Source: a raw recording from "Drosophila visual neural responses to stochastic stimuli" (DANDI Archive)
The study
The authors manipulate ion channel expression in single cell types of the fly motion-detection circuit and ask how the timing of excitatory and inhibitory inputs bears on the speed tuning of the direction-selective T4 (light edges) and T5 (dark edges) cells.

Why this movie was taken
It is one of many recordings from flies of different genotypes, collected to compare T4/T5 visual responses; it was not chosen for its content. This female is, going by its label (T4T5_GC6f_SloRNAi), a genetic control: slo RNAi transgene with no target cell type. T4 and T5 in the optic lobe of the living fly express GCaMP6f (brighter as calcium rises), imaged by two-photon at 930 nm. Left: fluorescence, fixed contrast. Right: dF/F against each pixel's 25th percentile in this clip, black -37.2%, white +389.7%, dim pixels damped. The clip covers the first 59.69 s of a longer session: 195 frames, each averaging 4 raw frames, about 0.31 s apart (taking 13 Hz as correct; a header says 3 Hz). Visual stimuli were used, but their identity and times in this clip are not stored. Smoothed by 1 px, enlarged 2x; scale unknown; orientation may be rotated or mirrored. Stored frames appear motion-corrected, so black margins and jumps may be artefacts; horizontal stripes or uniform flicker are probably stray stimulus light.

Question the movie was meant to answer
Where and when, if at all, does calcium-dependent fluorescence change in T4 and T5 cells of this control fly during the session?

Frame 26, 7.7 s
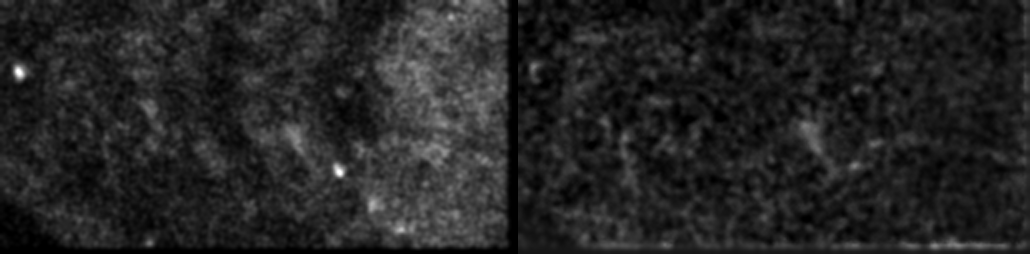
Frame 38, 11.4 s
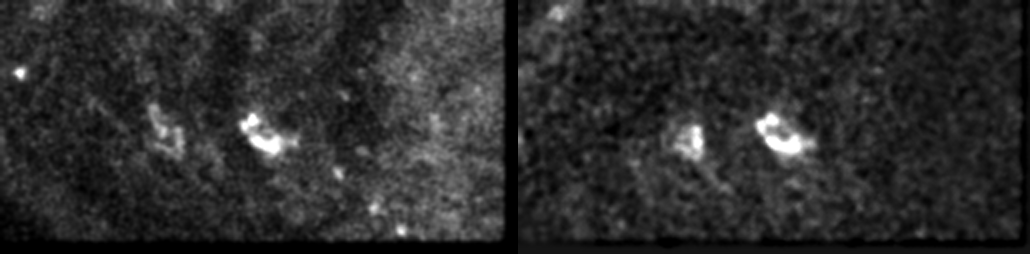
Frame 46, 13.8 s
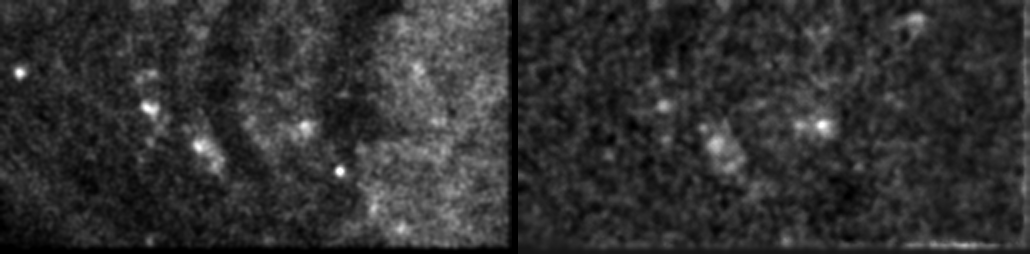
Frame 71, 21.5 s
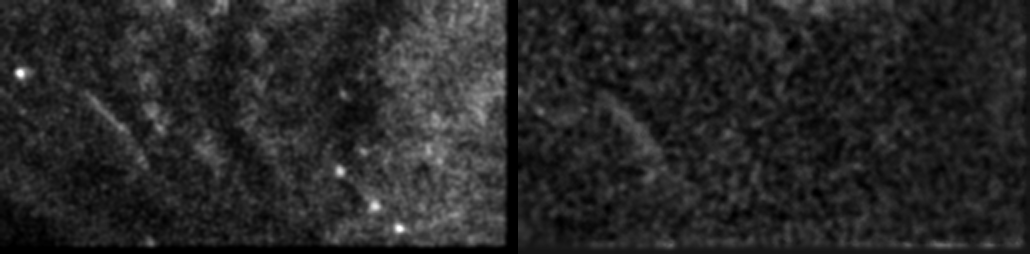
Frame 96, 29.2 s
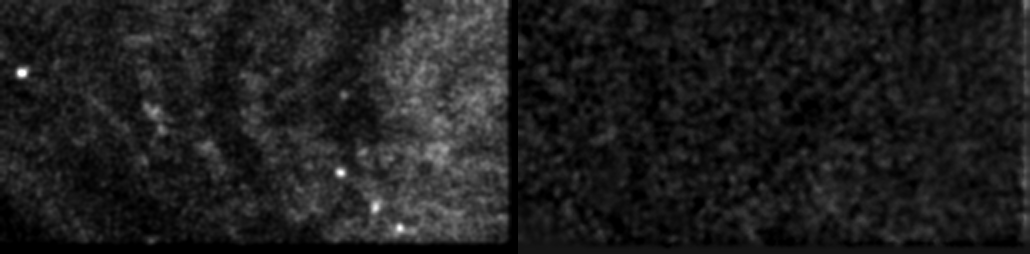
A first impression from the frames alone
Band 1 runs in one fixed order about 2 s before each rising-light sweep, even when that sweep then runs the opposite way. Seen: band 1 starts near the compact-spot end and ends at the far end in all three rising-light periods: about 7.7-9.5 s (weak), 31.4-32.9 s and 55.4-58.2 s. The following sweeps run away from the compact spots at 10.2 and 58.2 s but toward them at 33.8 s. Band 1 therefore recurs every 24 s, while the partner choice of bands 3/4 recurs every 48 s. Inference: one edge crossing once does not easily explain two opposite orders within about 3 s. Either each light period contains more than one motion direction, or band 1 cells follow another visual axis or a wide-field brightness change. A third option is that staggered calcium decay mimics motion. The notes describe each event but not this mismatch.

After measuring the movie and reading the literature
Early fly motion-layer response, seen in one fly
In one of six flies, a layer of motion-detecting nerve endings lit up from its middle outwards before each of three light-edge sweeps, whichever way the sweep then ran; five other flies on the same stimulus cycle lacked it, so it probably reflects what this fly could see, though that cause is untested.

Limits first. The cause cannot be tested: no stimulus log, screen geometry or layer marker is available, and the finding rests on three events in one fly.

T4 and T5 axons end in four lobula plate layers, each preferring one direction (established; PMC8769539). I take band 1, nearest the glow, as layer 1 (inference).

What is seen. Kymographs show band 1 active before the sweep in 3 of 3 light periods, 24 s apart, with band-mean rises of 0.73, 1.30 and 1.16 against about 0.1 before both dark sweeps. Band 2 then sweeps one way, the other way, and the first way again (rho -0.99, +0.99, -0.89), while band 1 keeps its order (rho between events 0.68-0.90). So the mismatch is real, though only one sweep of three ran the opposite way. The order itself was misread: onset is earliest mid-band in 60 of 60 contour and smoothing tests and spreads outwards over 0.5-0.9 s; the lower arm is robust, the upper weak on some contours. The lead is 2.5, 1.85 and 2.8 s. Other bands, neurites and the rim brighten weakly too.

Is it general? No. Five other flies share the stray-light cycle, and all five show opposite orders in the first two light sweeps (rho -0.82 to -0.96). None shows the early event: at most 1.8% of blocks in the first period against 12.8% here, where the sweep recruits 9.8-58.3%. The largest later value, 7.6%, is probably an early sweep. It is not proven that layer 1 was in focus in all five; in one, tissue near the glow is visible and silent.

What it may mean. Reversing sweeps with two co-active bands suit oblique edges, as diagonal gratings drive both component regions (PMC5047565). The early event most likely reflects part of the light edge, or its reflection, visible only to this fly (about 50%). Light-only occurrence fits, but no reflection was seen. A session-specific stimulus (22%) or wide-field brightness response (13%) remains open; stray light also rose early in this session. Decay fails because onsets are ordered. Four-frame averaging blurs timing to about 0.3 s but cannot create the repeated order.

Source and literature. The paper could not be opened; the record and abstract do not mention this. No passage read describes the sequence. It needs no new biology; the stimulus log and screen position should settle it.

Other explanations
1. This session had a different or additional stimulus, such as two motion directions per light period (22%). For: extra early response, and stray light rising at 26/103/181 here against about 29-39/103-110/185-193 in the others. Against: the rest of the cycle matches. Part of the early rise here may be out-of-focus fluorescence, and the corner of the image rises only 1.1-2.6 grey levels.
2. Wide-field ON response (brightness step) in band 1 (13%). For: light-only, same order each time, weak co-activation, upper arm nearly simultaneous on some contours. Against: 0 of 5 other flies show it although brightness rises there too; the lower arm is clearly delayed.
3. Real fly-specific visual axis, pathway or state (8%). Not excluded; needs receptive-field mapping.
4. Other layers or depth: band 1 out of focus in the other five flies, so the event may be general (5%). Possible for some; weakened by rec_15982171.
5. Calcium decay mimicking motion (under 2%): the order is in the onsets.
6. Motion, splice or processing artefact (under 2%): at most 1.6 px shift, 0 of 5 sham windows in this movie, same result unregistered.

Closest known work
Nearest opened: PMC8769539 (Henning et al. 2022; passages read). T4/T5 terminals in layers A-D, GCaMP6f, ON and OFF edges in eight directions; layers A and B hold dorsal and ventral subgroups tuned to opposite diagonals. Same: layer-specific, retinotopic edge responses. Left as new: one layer firing in a fixed middle-outwards order before a sweep of either direction, in 1 fly; not described in the passages read.
PMC5047565 (Yue et al. 2016; opened): diagonal gratings activate regions overlapping those of both component directions. Same: fits band 2 with band 3 or 4. Differs: no onset order.
PMC10522332 (opened, passages): three screens over 270 degrees; T4 and T5 told apart by light and dark edges. Same: likely type of rig. Differs: no such sequence.
PMC5582866 (abstract only): four subtypes each for ON and OFF.

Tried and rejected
End-to-end order in band 1: rejected, earliest row mid-band in 60 of 60 tests. Calcium decay: onsets are ordered. Motion or registration: small shifts, same result unregistered. Contour choice: lower arm survives all, upper arm weakens to rho -0.25 to -0.53 on some. General response to this cycle: 0 of 5 other flies, with positive controls; the second early window of rec_15982191 gave 7.6% and is probably an early sweep, and one sham window in rec_15982294 gave 11.5%, a residual response or motion there, so that fly is the weakest control. Could not be run: alignment to a stimulus log, eight-direction edges, receptive fields, layer markers. Processing: 4-frame averaging (0.31 s) limits timing to a frame or so but cannot create a 0.5-0.9 s order repeated three times; single-plane imaging hides depth; the clip covers only three light periods, and the percentile baseline and display damping were bypassed by using the left panel. All ten searches were used; none showed the sequence.

